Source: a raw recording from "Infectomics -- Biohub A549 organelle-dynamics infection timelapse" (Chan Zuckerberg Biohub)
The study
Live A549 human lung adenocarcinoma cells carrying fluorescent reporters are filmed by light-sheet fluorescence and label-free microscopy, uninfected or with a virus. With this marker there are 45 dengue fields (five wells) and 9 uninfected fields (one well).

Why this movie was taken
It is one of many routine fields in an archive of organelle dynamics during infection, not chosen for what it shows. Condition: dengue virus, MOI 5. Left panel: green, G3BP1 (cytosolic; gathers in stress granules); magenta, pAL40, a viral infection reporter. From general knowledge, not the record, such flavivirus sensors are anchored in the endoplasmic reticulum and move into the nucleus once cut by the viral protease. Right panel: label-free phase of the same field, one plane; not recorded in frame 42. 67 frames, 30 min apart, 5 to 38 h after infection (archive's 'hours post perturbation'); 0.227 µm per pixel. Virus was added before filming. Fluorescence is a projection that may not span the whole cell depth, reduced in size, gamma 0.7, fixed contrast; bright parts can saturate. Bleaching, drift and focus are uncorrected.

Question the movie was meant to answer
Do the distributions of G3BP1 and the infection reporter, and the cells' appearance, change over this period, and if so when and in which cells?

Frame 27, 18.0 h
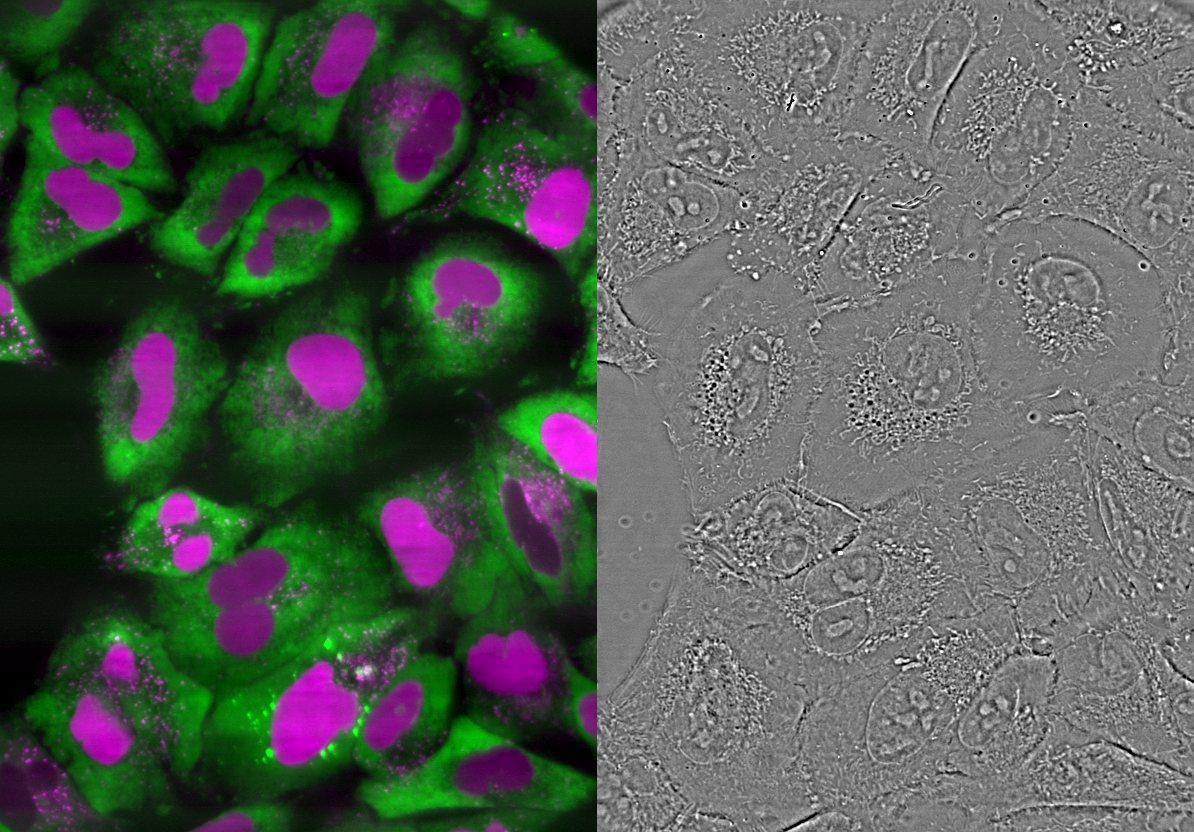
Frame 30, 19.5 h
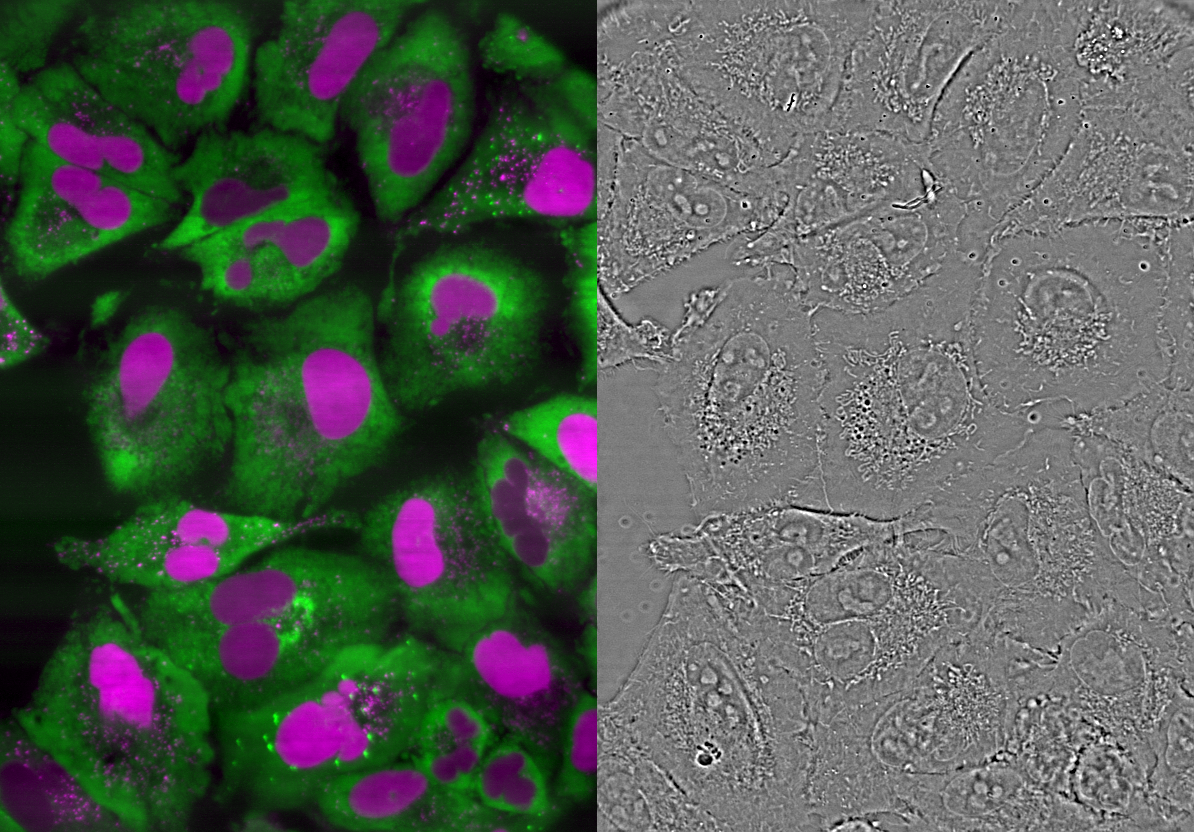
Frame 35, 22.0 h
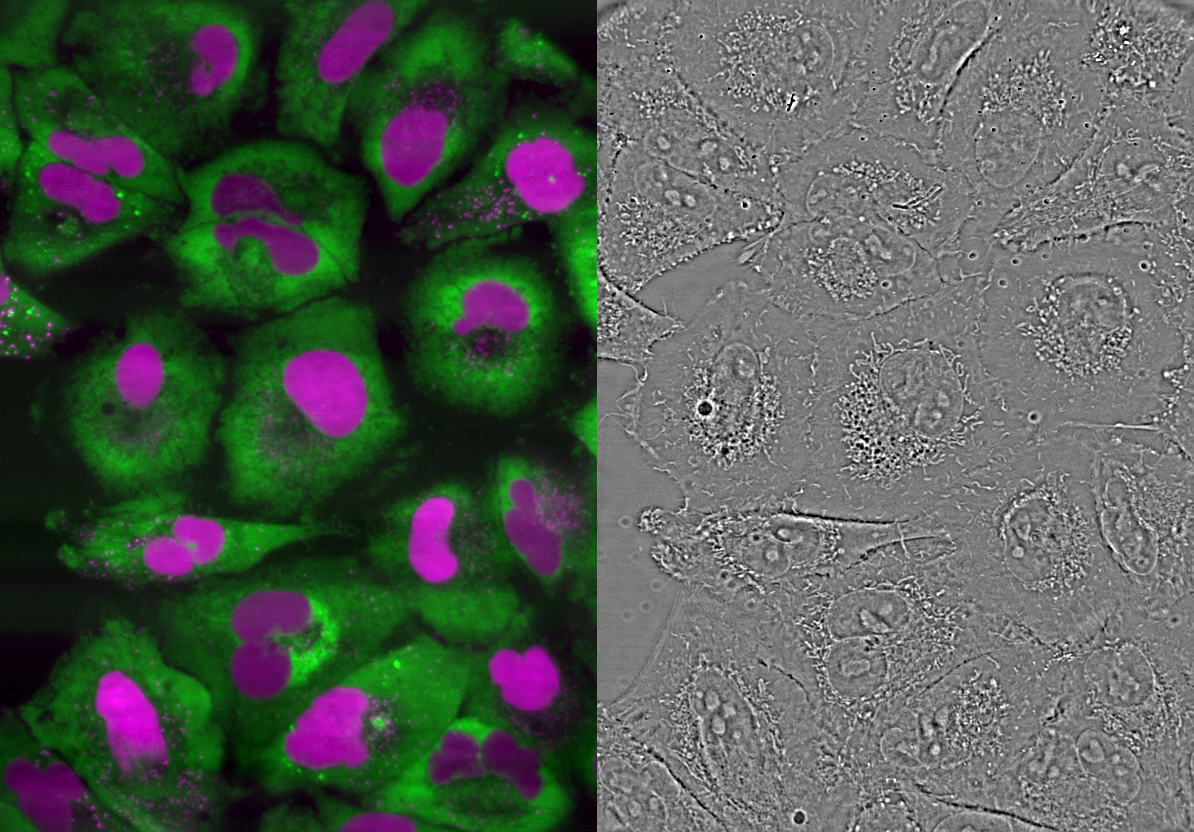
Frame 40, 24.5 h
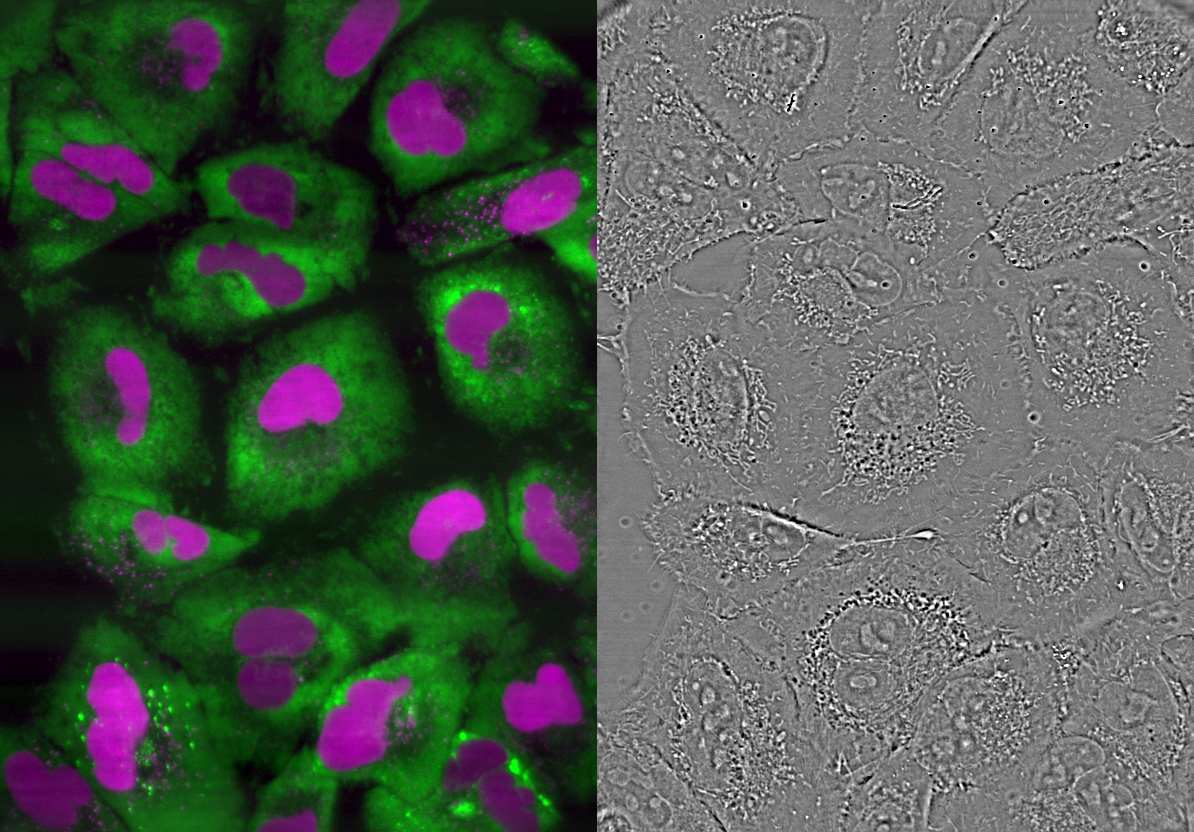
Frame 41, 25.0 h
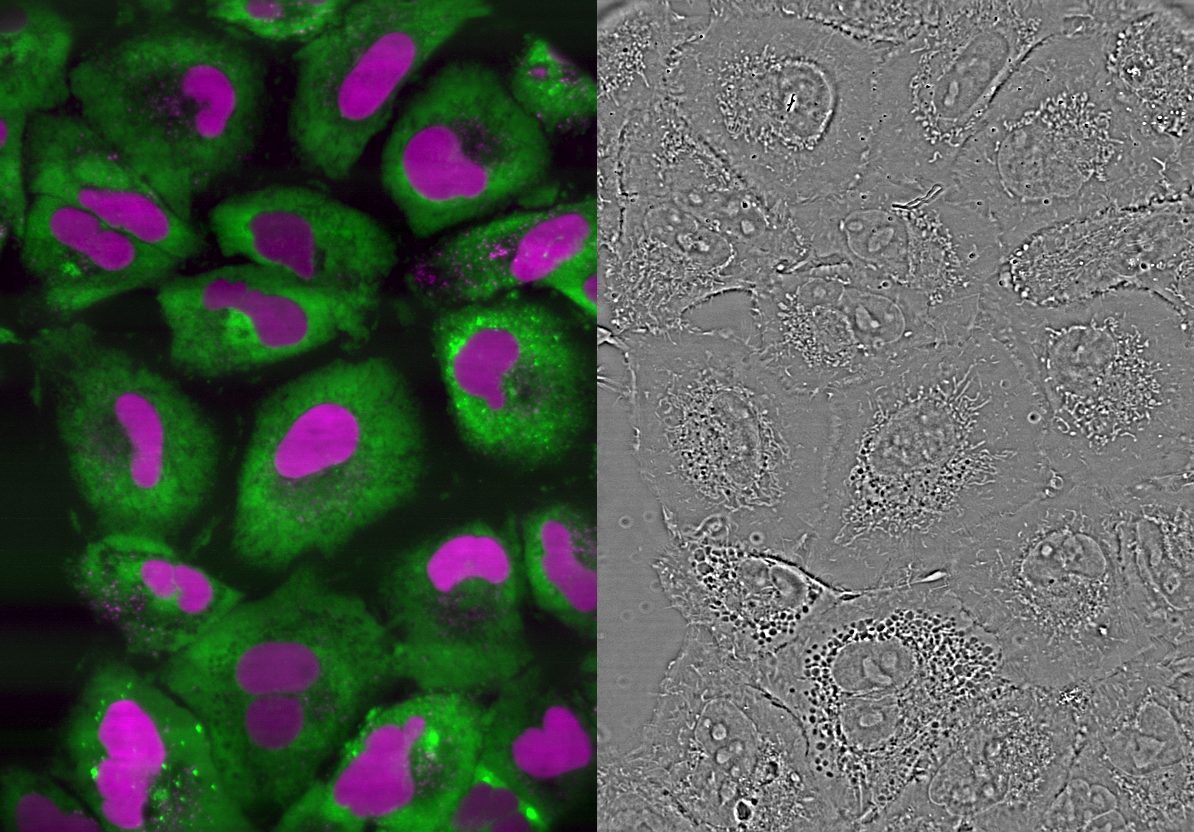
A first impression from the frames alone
G3BP1 forms juxtanuclear rings, crescents and patches distinct in shape from scattered granules. Seen: at 17 h the broad lower-edge cell already has a small G3BP1 ring inside its juxtanuclear puncta zone, and at 18 h a focus where G3BP1 and reporter overlap. This is earlier than the patch noted at 22 h. A ribbon then crescent forms beside the binucleate nuclei from 19 h. One central sister wraps G3BP1 around a dark round hole at 25-28.5 h and later holds a very bright patch to 38 h. In the lower-right cell at 30-32 h the patch occupies a vacuole-free pocket at the nuclear indentation. Inference: G3BP1 may coat or fill the gaps of a remodelled organelle or replication zone, or may be granules gathered at the centrosome. Granules merging with patches late in the movie keep both possible.

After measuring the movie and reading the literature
Stress-granule protein pools beside nuclei in dengue-infected cells
In some dengue-infected lung cells, found in all four infected wells examined, the stress-granule protein G3BP1 gathers for hours in a broad patch or ring beside the nucleus, and no clear case was found in two fields of the one uninfected well; what the patch is remains untested.

What the patch is made of cannot be tested here: the record has no ER, dsRNA, viral-protein or translation-factor marker and no drug treatment. What can be checked is whether it exists, and it does.

G3BP1 is normally spread through the cytosol and gathers into round granules under stress. In this movie 4 of 4 named cells also form a broad patch, crescent or ring against the nucleus. In the binucleate cell it is absent at 16-17 h, begins near 18.5 h and at 22 h is 3.7 times the cell's cytoplasm and twice the brightest tenth of its surround. In the left sister it lasts from about 23.5 h to 38 h, peaking near 35 h and then halving; its dark hole comes and goes. The lower-edge ring at 17 h is real, but granules were there first.

Patches occur in 3 of 3 other dengue movies opened, and none was recognised in 2 uninfected movies from one well. In a partly blind sort, 14 of 48 dengue crops and 0 of 24 uninfected crops were clear; crops repeat cells, A2 gave none, and 2 of 6 doubtful crops were uninfected. An automatic count did not separate A2 and A3 from controls. How many infected cells have a patch was not counted.

Thickness is disfavoured, not excluded: patches precede vacuoles in three cells and green far exceeds magenta at the bright stage in two, but at onset in the binucleate cell magenta rose as much as green. A partial-depth projection and focus shifts could alter rings and apparent losses.

My best guess, about 50%, is G3BP1 at the perinuclear ER-derived replication compartment, by place, size, shape and infection dependence. Live ER imaging shows such compartments (PMC10754076), and G3BP1 joins dsRNA in fixed Zika-infected cells (PMC6613768), the nearest paper opened. Clustered stress granules remain at about 30%, supported by cells in which granules or blobs come first.

The idea that flaviviruses recruit G3BP1 is known (PMC11962251), and DENV-2 RNA binds it (PMC4081823). What I did not find in print is a live dengue time course of such a pool beside granules. Exchange between the two is suggested by eye in 2 cells, contradicted in order or exclusivity by 3 others, and unmeasured because both scripts failed. No source paper reports any of this.

Overall: a real, recurring appearance whose identity is untested.

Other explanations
1. Stress granules clustered or fused near the centrosome, about 30%. For: grainy patches; granules first in the lower-edge cell; blobs turning reticulate in A3 at frames 37-45. Against: smooth or reticulate texture, rings, hours without granules in the left sister. Deciding test (eIF3, poly(A), cycloheximide) cannot be run.
2. Cytosolic protein filling a thick or vacuole-free pocket, about 15%. For: magenta up to 2.9x at the binucleate onset and about 2x in the lower-right cell. Against: patches precede vacuoles in the binucleate, left-sister and lower-right cells; at the bright stage green far exceeds magenta in the first two; no clear case in controls.
3. Aggresome or lysosomal accumulation of tagged G3BP1, about 5%. For: overlap with reporter puncta. Against: not seen in uninfected cells. Not tested. Overexpression of the tagged protein could exaggerate any of these.

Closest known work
Nearest: PMC6613768 (opened). Fixed Huh7 cells, Zika, one day: G3BP1 goes from diffuse to strongly co-localised with dsRNA, partly with NS5, and with E protein, and sediments with replication complexes; the Fig. 5 caption describes this. Same: infection-linked relocalisation of G3BP1. Differs: Zika, fixed, no time course. Left as new: a live dengue time course in which a large juxtanuclear pool is seen beside, and distinct in shape from, granules; whether it is the same compartment is unknown.
PMC4081823 (opened): DENV-2, Huh7; G3BP1 binds viral sfRNA and co-localises with it in puncta (Fig. S6 caption). Same virus and protein; fixed, puncta not patches.
PMC10754076 (opened): live ER imaging of perinuclear main replication compartments in Zika, dengue in its supplement. Same place and size range; no G3BP1 in the passages read.
PMC11962251 (opened): review; flaviviruses recruit G3BP1 to replication sites; dengue induces delayed granules.
PMC12282152 (abstract only): arterivirus recruits G3BP1 to replication sites without true granules.
PMC13387004 (abstract only): HCV, G3BP1 at lipid droplets while still able to form granules.

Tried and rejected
Automatic patch detector came out unspecific: at its strictest setting late counts per frame were 4.8 in B3, 2.6 in B1, 1.8 in A2 and 1.7 in A3, against 1.6 in both controls, so A2 and A3 were not separated from controls. In control A1 001002 it also rose over time (1.0 to 1.6). Used only to propose crops. The crop sort was only partly blind: I had seen the fields, and granules betray infection. It found none in A2, though a check shows two A2 cells at earlier frames. Patch-to-granule exchange: both scripts failed (script error in a check, over-masking); their partial output is not used, and no analysis calls remain to repeat it. Binucleate track after frame 38 rejected, anchor lost.

